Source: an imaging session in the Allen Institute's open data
# A still picture, a moving code: mouse visual cortex at the start of training

For 109 seconds, a mouse looked at one motionless set of vertical stripes. Its primary visual cortex neither fell silent nor held still. Activity passed slowly from one set of neurons to the next, jumped abruptly, and began to slide again. Two separate halves of the recorded population traced the same path. The likeliest reading is that these cells keep reporting where the stripes fall on the retina, and that the eye was creeping and flicking across them.

This could be seen because the mouse was a beginner. It licked too early again and again, and each early lick postponed the next picture. Its impatience turned a test of change detection into a test of what cortex does when nothing changes.

## The circuit and the task

Primary visual cortex (V1) receives signals from the eye by way of the thalamus, chiefly in layer 4, which drives layers 2 and 3 above it. Layer 1, at the surface, holds a sparse set of inhibitory neurons among fibres arriving from elsewhere in the brain. Many V1 cells prefer edges of one orientation. The classical "simple" cells also care where the light and dark parts lie, whereas "complex" cells do not.

The mouse, a four-month-old male, expressed the calcium indicator jGCaMP8s in neurons of all kinds, tethered to ribosomes so that it stays mostly in the cell body. Excitatory and inhibitory cells are therefore mixed here. With the mouse's head fixed, a two-photon microscope followed 1,695 neurons for an hour, 9.5 times a second, in eight planes 400 µm wide. The planes lay 41 to 316 µm deep, from layer 1 to roughly the top of layer 4. Activity is given as the percentage rise in fluorescence above baseline (ΔF/F). It includes some background glow from surrounding tissue, so I note where subtracting that in full matters.

In this early stage of the Allen Institute's change detection task, a grating of black and white stripes stays on the screen until it is replaced by one turned through 90°. A lick within a second earns water (Groblewski et al., 2020). There were 293 changes, 20 with free water, among four gratings: two vertical and two horizontal. I call the two of each orientation versions A and B. The pictures were not available, so I infer which pair is vertical from their labels and, from the published design, take B to be A with black and white swapped.

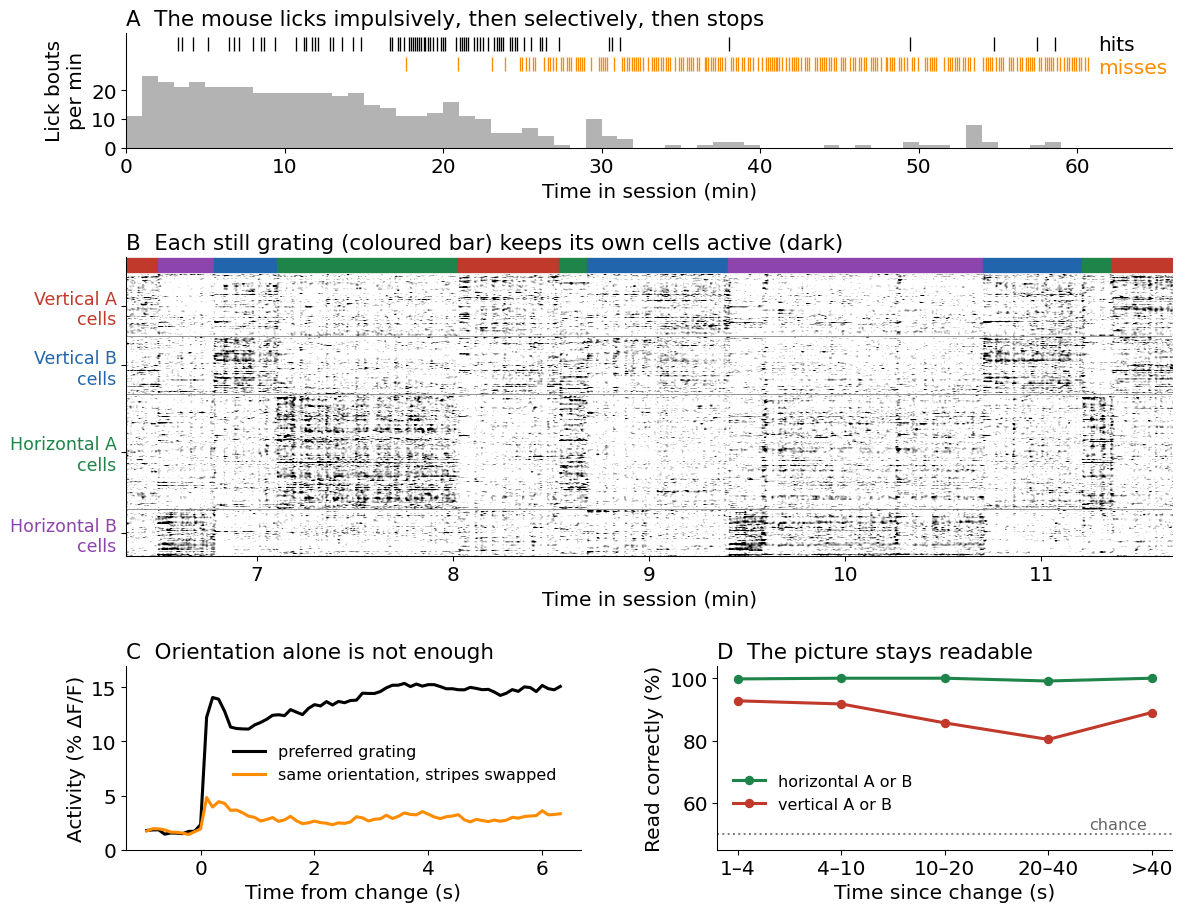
The mouse passed through three states (panel A). For 17 minutes it licked about every 2.9 s, spoiled 90% of trials, and kept each grating on screen for a median of 30 s. For the next ten minutes it performed well. It answered 44 of 56 changes (79%), typically in 0.5 s, against 7% licking at comparable moments without a change. Then it all but stopped, answering 9 of the last 193 changes that required a lick. It rocked and fidgeted on its wheel throughout but hardly ran.

## 1. Each still grating keeps its own cells active

Seconds after a change, 85% of neurons still showed some dependence on which grating was present (74% with background fully subtracted). In 258 cells (15%) the dependence was strong, with the grating explaining over a fifth of the variation between trials. These strongly selective cells formed four groups, one for each picture (panel B).

Orientation alone did not drive them (panel C). On trials not used to choose them, selective cells held 14% ΔF/F for their preferred grating, 2.8% for the swapped version and 1.4% for the other orientation. In 83% of them the swapped version gave less than half the preferred response. They behave like simple cells, which need light and dark in the right places.

On the 11 longest presentations the groups retained about 55% of their early response after 35 to 40 s. The decline was not simply fatigue. Overall activity did not fall, and under vertical stripes the other version's cells took over, rising from 3% to 11% ΔF/F. The population identified the orientation in every one of 3,164 held-out seconds, and it still distinguished the versions more than 40 s after a change (panel D). Sustained input from the retina and thalamus is the simplest explanation, perhaps refreshed by tiny eye movements.

One group was odd. The cells preferring horizontal B were also active in the 20 s before and after the task, with no grating present, at 16% and 10% ΔF/F. Their own grating gave 17%, while the other three groups stayed at or below 3% without a grating. My guess is that they favour an evenly lit patch, which one broad stripe happened to supply. Preferring a grating need not mean detecting its edges.

## 2. Vertical stripes place the population on a ring

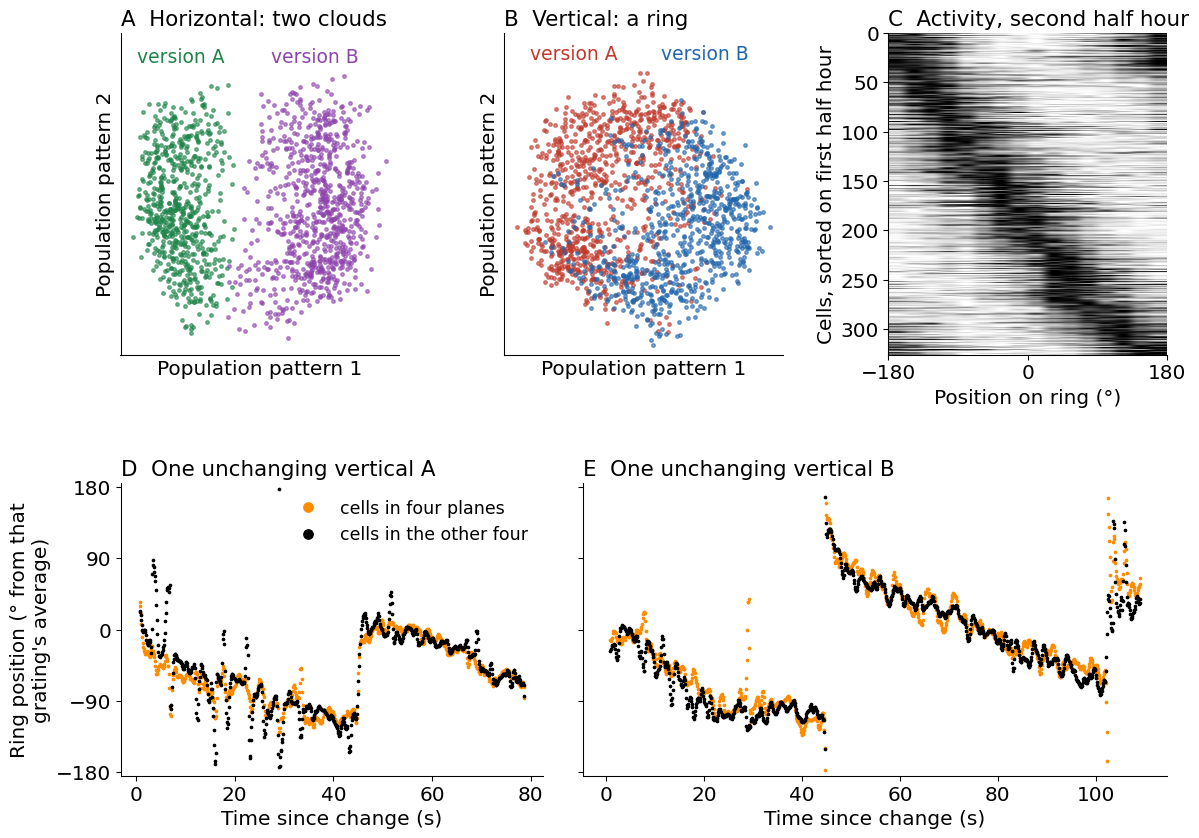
The two orientations behaved differently. In panels A and B, each dot is one second of activity, and nearby dots are similar population patterns. The horizontal gratings gave two separate clouds, which were confused in only 2 of 1,473 seconds. The vertical gratings were confused in 181 of 1,691 seconds, because their patterns spread around one continuous ring. Each version favoured one side but strayed into the other's territory.

Individual neurons occupied their own arcs of this ring (panel C). In 326 cells (19%), ring position read from the other planes explained more than a tenth of the activity under vertical stripes. No cell reached that level when the timing was mismatched. For the typical ring cell, ring position explained 17% of its variation, whereas the version actually on the screen explained 3%.

Ring cells grew commoner with depth: 2% of cells at 41–80 µm, 11% at 122–153 µm and 32% at 241–316 µm. Cells lying close together were hardly more alike in preferred position than distant ones.

A ring is what position-sensitive cells should produce if a repeating pattern slides across them. A shift of one full stripe cycle restores the original image, so the sequence of active cells closes on itself. The depth gradient, which held among cells of similar signal quality, would fit a position signal that is strongest near the thalamic input.

## 3. The pattern creeps and jumps as an eye would

While the screen stayed fixed, the population moved around the ring in a sawtooth (panels D and E show the two longest vertical presentations). It crept at a median of 2° of ring per second, a pace of one lap in three minutes. The direction was the same in 91 of 127 uninterrupted stretches, and in 22 of the 27 longest. Both versions favoured that direction.

Jumps of more than 45° interrupted the creep 59 times in 20 minutes of steady vertical viewing. They had a median size of 101° of ring, were complete within about 0.3 s, and 41 of them went against the creep. A wheel movement accompanied 76% of jumps, compared with 51% of nearby random moments.

Other work points to the eyes. Head-fixed mice make rapid eye movements, or saccades, almost entirely along the horizontal axis, at about 3.1 per minute in one study (Miura and Scanziani, 2022). The jumps here came at two to five per minute, depending on how small a step is counted. Such saccades accompany attempts to turn the head (Meyer et al., 2020). A sideways eye movement shifts vertical stripes across the retina but merely slides along horizontal ones, which would explain why only one orientation makes a ring.

The ring position also survived interruption. After a horizontal grating had intervened for about nine seconds, the population resumed a median of 37° from where it had left off, against 56° for shuffled pairings. This allows for a half turn when the other version came back, and it held in those cases too. Gaze direction would carry over in this way. Fatigue in the previously active cells would not easily do so.

An imaging fault is unlikely. Two sets of cells in alternate planes agreed on ring position to within a median of 8°, and about 95% of the jumps found in one appeared in the other. Subtracting the background in full left the ring intact.

Still, no eye measurements were available, so gaze remains an inference, and sideways gaze cannot explain everything. Horizontal patterns almost never crossed to the other version, yet they lost about half their resemblance to themselves in 12 s, against two thirds for vertical ones. If the inference is right, part of what looks like trial-to-trial noise in these neurons is an accurate report of a shifted image.

## 4. A brief burst gives way to a slower build-up

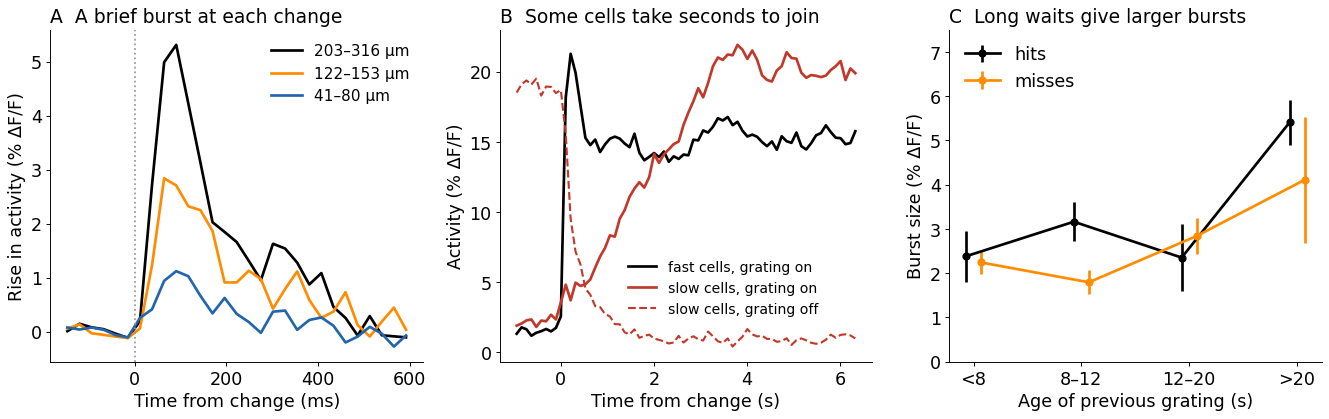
Each change set off a brief burst, seen in half of all neurons (31% with background fully subtracted). It began within about 50 ms, peaked at 70 to 90 ms and had halved by about 160 ms (panel A). It recruited 28% of cells in the two shallowest planes, 65% at 203–241 µm and 50% below that. Greater responsiveness with depth has been reported before (O'Herron et al., 2020).

The cells that led the burst were mostly not those that led the lasting activity. Of the tenth of cells with the largest bursts, only 24% were also in the top tenth a few seconds later. Chance would give 10%, and the burst's own membership repeated at 72% across separate trials. These were not separate populations, however: 69% of the strongly selective cells also burst when their own grating appeared.

The strongly selective cells joined in a reproducible order (panel B). Of the 258, 63% reached half their sustained level within 0.3 s, but 25% took longer than 0.7 s. On separate trials, slow cells needed a median of 1.3 s, and their average kept climbing for three to four seconds. They appeared in all four groups and rose slowly on unrewarded trials too. A sluggish indicator is a poor explanation, because the same cells lost half their signal within about 0.3 s when their grating was replaced.

The population's description of a new picture therefore goes on forming long after the mouse has answered. One possible mechanism is that the burst recruits inhibition, which holds the slow cells down until it fades. Slowly strengthening excitation would look the same here.

## 5. V1 still registers the changes the mouse ignores

When the mouse stopped working, its cortex went on reporting the screen. Within 140 ms of a change, the population identified which of the four gratings had appeared on 88% of missed trials and 95% of answered ones. Knowing only the previous grating would give about 50%. Nearly all the errors on misses confused the two vertical versions.

The burst was larger on hits than on misses, 3.4% against 2.2% ΔF/F across all cells, which looks like an effect of attention. But the impulsive mouse had also waited longer before its hits, and longer waits went with larger bursts (panel C). The burst averaged 5.2% when the previous grating had stood for more than 20 s, and 2.2% when it had stood for under 12 s. Allowing for waiting time halved the advantage of hits to 0.6 percentage points, within the noise. Allowing also for the body movement that accompanies an answer left 0.2. Long exposure may adapt the inputs serving the old picture while those serving the new one recover.

Engagement may still contribute. Long waits fell mostly early in the session, and the waiting effect was not significant among misses alone. Also, at about 0.3 s the grating was more readable on hits than on misses, 97% against 80%. Even so, the fall from 79% to 5% of changes answered far exceeds any loss of visual information. The cause probably lies in motivation, beyond this circuit.

## 6. Licks and fidgets boost the picture already present

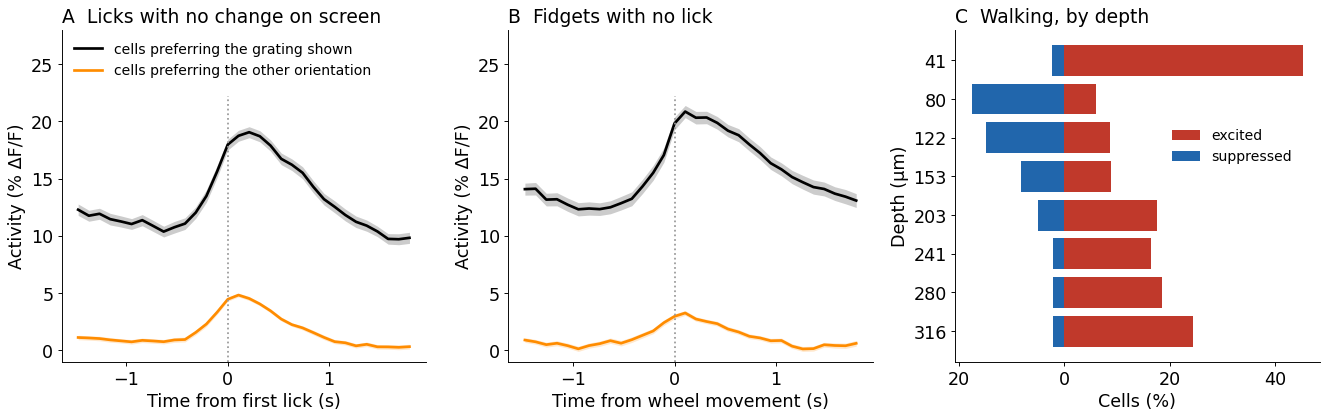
The impulsive licks left a large mark. Around 311 bouts made with no change on the screen, 85% of neurons became more active (46% with background fully subtracted). The average rise over about half a second, 2.9 percentage points, nearly matched the 3.4 produced by real changes in the same part of the session. It was halfway up 0.19 s before the tongue touched the spout, so contact cannot have started it. The body was involved too, since the wheel moved in 93% of bouts.

The pulse depended on what was being seen (panel A). Cells preferring the grating on screen gained 7.1 points, while cells preferring the other orientation gained 3.4. The same neurons exchanged roles when the grating changed, which mechanical shaking of the brain would not readily explain. Nor was licking necessary. In 227 wheel fidgets without a lick, the gains were 7.2 and 2.3 points (panel B), and largely the same cells took part.

Movement thus comes with a widespread push, which is most effective in cells that vision is already driving. Arousal or motor signals could do this by lifting cells that are near or above firing threshold. Small eye movements that refresh the retinal image could also do it. In monkeys, apparent movement signals in visual cortex largely disappear once changes in retinal input are accounted for (Talluri et al., 2023). This session cannot separate the two.

## 7. Walking recruits layer 1 most of all

The mouse walked for only 81 s of grating time, in short snatches averaging 3.5 cm/s, so this result is tentative. Compared with stillness under the same grating, walking excited 15% of neurons and suppressed 7%, where chance would give 0.5% each. Individual cells' effects were moderately repeatable between the two halves of the session (correlation 0.54).

The effects were layered (panel C). At 41 µm, in layer 1, about half of the 42 cells were excited and one was suppressed. None of these 42 was a ring cell. Below 200 µm, 19% were excited and 3% suppressed. In between, at 80–122 µm, average activity hardly changed. Suppressed cells there seemed to outnumber excited ones, 16% to 8%, but the surrounding tissue dimmed slightly too. With background fully subtracted the two were about level, at 10% and 8%, whereas the excitation above and below remained.

Locomotion is known to recruit several classes of inhibitory neuron in V1 (Pakan et al., 2016). A plausible guess is that layer 1 cells, driven by arousal, cancel the extra excitation in the neurons nearest them while deeper cells keep it. Neither the cell types nor that connection were measured here.

## 8. Preferences outlast the collapse in behaviour

Of the cells strongly selective in the first half hour, 85% preferred the same grating in the second. Trial-to-trial variation alone would leave 92% unchanged. Between the first and last 20 minutes or so, the figure was 70% against an expected 82%. Some real change therefore occurred, and it was not explained by loss of focus, since the planes drifted by at most 1.5 µm.

The population message was steadier than its members. The patterns present while the mouse was working identified the orientation after all 208 later changes, and the exact grating after 91% of them. Ring cells shifted their preferred positions by a median of only 9° between halves.

Sideways gaze is an unlikely cause of the turnover, which fell mainly on horizontal cells. From start to end, 33% of them switched preference against an expected 13%, compared with 26% against 21% for vertical cells. Changes in arousal or adaptation could produce this without any rewiring.

## What this suggests

In this one mouse, on one day, upper V1 reported each new picture with a fast burst and then kept up a lasting signal of how the stripes lay. That signal swelled briefly with body movements, and both signals persisted when the animal stopped working.

That poses a problem for a learner. Licks raised overall activity about as much as real changes did, and the ring jumps exchanged the active cells with no event on the screen. Neither more activity nor different activity is therefore a safe cue for water. Orientation was safe, and it was readable at every second tested. Learning this task may consist largely of downstream circuits coming to use that signal and to discount what the mouse's own movements do to its cortex.

